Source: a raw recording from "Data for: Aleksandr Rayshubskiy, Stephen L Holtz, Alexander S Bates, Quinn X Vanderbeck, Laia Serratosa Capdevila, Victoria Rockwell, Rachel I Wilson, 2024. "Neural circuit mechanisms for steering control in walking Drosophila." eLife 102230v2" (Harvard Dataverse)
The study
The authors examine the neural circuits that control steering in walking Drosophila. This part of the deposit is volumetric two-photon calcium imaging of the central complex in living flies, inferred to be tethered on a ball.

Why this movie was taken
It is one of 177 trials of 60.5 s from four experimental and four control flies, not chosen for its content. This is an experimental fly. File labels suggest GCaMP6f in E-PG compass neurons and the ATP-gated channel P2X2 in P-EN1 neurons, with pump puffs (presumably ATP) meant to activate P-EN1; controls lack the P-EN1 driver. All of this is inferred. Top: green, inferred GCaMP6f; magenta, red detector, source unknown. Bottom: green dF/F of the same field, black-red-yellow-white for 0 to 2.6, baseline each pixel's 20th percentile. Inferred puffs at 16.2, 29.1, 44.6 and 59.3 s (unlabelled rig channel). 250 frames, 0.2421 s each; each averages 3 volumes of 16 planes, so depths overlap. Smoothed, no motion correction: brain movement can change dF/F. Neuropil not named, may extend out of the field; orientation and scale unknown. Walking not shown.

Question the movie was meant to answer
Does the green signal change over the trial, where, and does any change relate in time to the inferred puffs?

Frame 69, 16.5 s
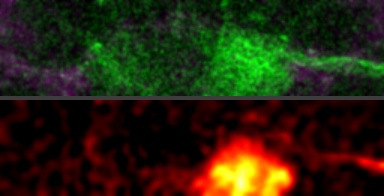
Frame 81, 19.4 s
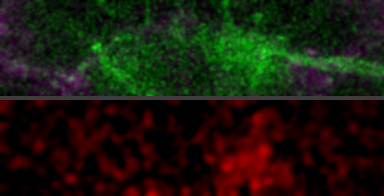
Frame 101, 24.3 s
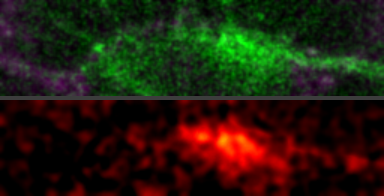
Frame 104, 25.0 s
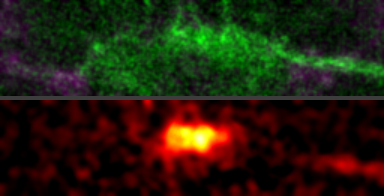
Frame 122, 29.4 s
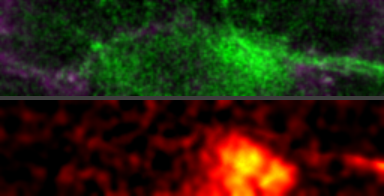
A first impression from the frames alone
Each of four inferred puffs lands activity on the same flank, whatever the starting bump position or strength. Seen: the flank lights at 16.5, 29.4, 44.9 and 59.8 s. Beforehand the crest was weak (puff 1), active at about 1.4 (puff 2), collapsing (puff 3) or compact and strong (puff 4). Established: natural P-EN drive shifts a bump relative to where it already is. Inference: a shared destination looks more like seeding or capture of a bump at a site set by which P-EN1 cells the ATP reaches than like adding a fixed angle. The starting positions span only crest to shoulder, so a similar fixed rotation is not fully excluded.

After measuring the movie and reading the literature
Each puff sends compass activity to one place
In 14 of 14 measurable puffs in two flies, a chemical puff, presumably of ATP, meant to activate the turn-signalling neurons was followed by the compass activity appearing at the same part of the ring, as the authors already say in their Methods.

The compass neurons of the fly brain hold one patch of activity, the bump, whose place on a ring stands for heading. P-EN1 neurons normally push it around the ring as the fly turns. Here P-EN1 cells are inferred to carry an ATP-gated channel and to be driven by puffs. Does a puff add a fixed angle or send the bump to a fixed place?

Two things were not tested. No opened movie is known to have a moved pipette, so the cause of the destination is inferred. And fly 19 alone cannot separate the two readings: its starts are all alike, so landings and shifts both cluster.

The observation holds. In the main movie 4 of 4 puffs light the same flank within one or two frames, with starts spread over 50 degrees and landings over 9. In three more experimental movies 10 of 10 measurable puffs do the same. Over these 14 puffs in two flies the landing resultant is 0.99, against at most 0.67 at random times, and the slope of landing on start is -0.09, where fixed rotation predicts 1. Fly 17 alone gives -0.11 (interval -0.18 to 0.06). Shifts of opposite sign to one place rest on a single good event; a second had almost no bump beforehand. The old sector is dark within a second in 12 of 14; the other two border the new bump. In control fly 01, one of seven puffs exceeded the 95% random-time level on a flank this fly also visits spontaneously; control fly 04 is too dim to count heavily.

Could the processing produce this? Depths are averaged, the lower ring is cropped, and each frame spans 0.24 s. Clustering survives other baselines, readouts, centres and removal of the lower sectors, but removing those sectors moves the landing angle by about 50 degrees, so its exact value is not meaningful. Frame averaging hides any fast sweep. Motion and red brightness change too little. The authors timed puffs by hand to get large jumps, which biases starts but does not create a common landing point.

So a fixed destination is supported for these two flies. That it reflects which P-EN1 cells the ATP reaches, near bridge glomerulus 4 according to the Methods, is reasonable but untested, as is seeding against a saturating push.

This is not new. The source Methods say that in a given experiment the bump tended to jump to the same location in every trial. A modelling paper describes the related result that stimulating heading cells moves the bump to the stimulated site. Only the slope is added.

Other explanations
Fixed rotation relative to the current bump, about 7%. For: natural P-EN drive acts this way; in fly 19 shifts cluster (0.93), and in the main movie they all share a sign (-109 to -161). Against: pooled and fly 17 slopes near zero, main-movie landings span 9 deg against 50 deg of starts, one well-supported opposite-sign shift.

Phase-dependent rotation (a strong push that stops at the edge of the stimulated P-EN1 set), not separable here from seeding a new bump, because frames are 0.24 s. It would also give a fixed destination.

Excitation simply added to the old bump, about 4%. Against: old sector gone in 12 of 14. For: fly17_23 at 14.0 s keeps 0.71 in the old sector and at 25.6 s 1.32, but both sectors lie on the shoulder of the new bump.

Motion, red bleed-through or pressure artefact, under 1%. Spontaneous movement, under 1%: all 14 flank rises exceed their movie's random-time maximum.

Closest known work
PMC12279373 (opened): the nearest; same data and same statement of a fixed destination. What is left is only a number for the pre/post slope.
PMC9286743 (passages opened): ring-attractor model reproducing Kim et al. 2017, where local optogenetic stimulation of heading cells moves the bump to the stimulated site, smoothly for small shifts and by jumps beyond about 90 deg. Differs in stimulating heading cells, not P-EN1.
PMC10881397 (passages opened): P2X2 and ATP in the bridge, but in PFL2 cells.
PMC10881393 (opened): no P2X2 use found.
PMC5440168 (not opened, abstract): P-EN type cells encode heading and angular velocity.
Green et al. 2019, the cited procedure, was not found and not checked; two ids tried from memory were not in the collection.

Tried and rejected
- Motion, red brightness, saturation: rejected.
- Readout, baseline, cropping and ring-centre choices: landing clustering survives all nine variants.
- Per-fly test: fly 19 alone is uninformative about fixed rotation.
- Calling both positive shifts in fly 17 good evidence: withdrawn for 25.6 s, which had almost no bump beforehand.
- Sweep versus jump: not resolvable at 0.24 s per frame.
- fly04 control: too dim to rely on. The 59.8 s puff of fly19_26: dropped, movie ends.

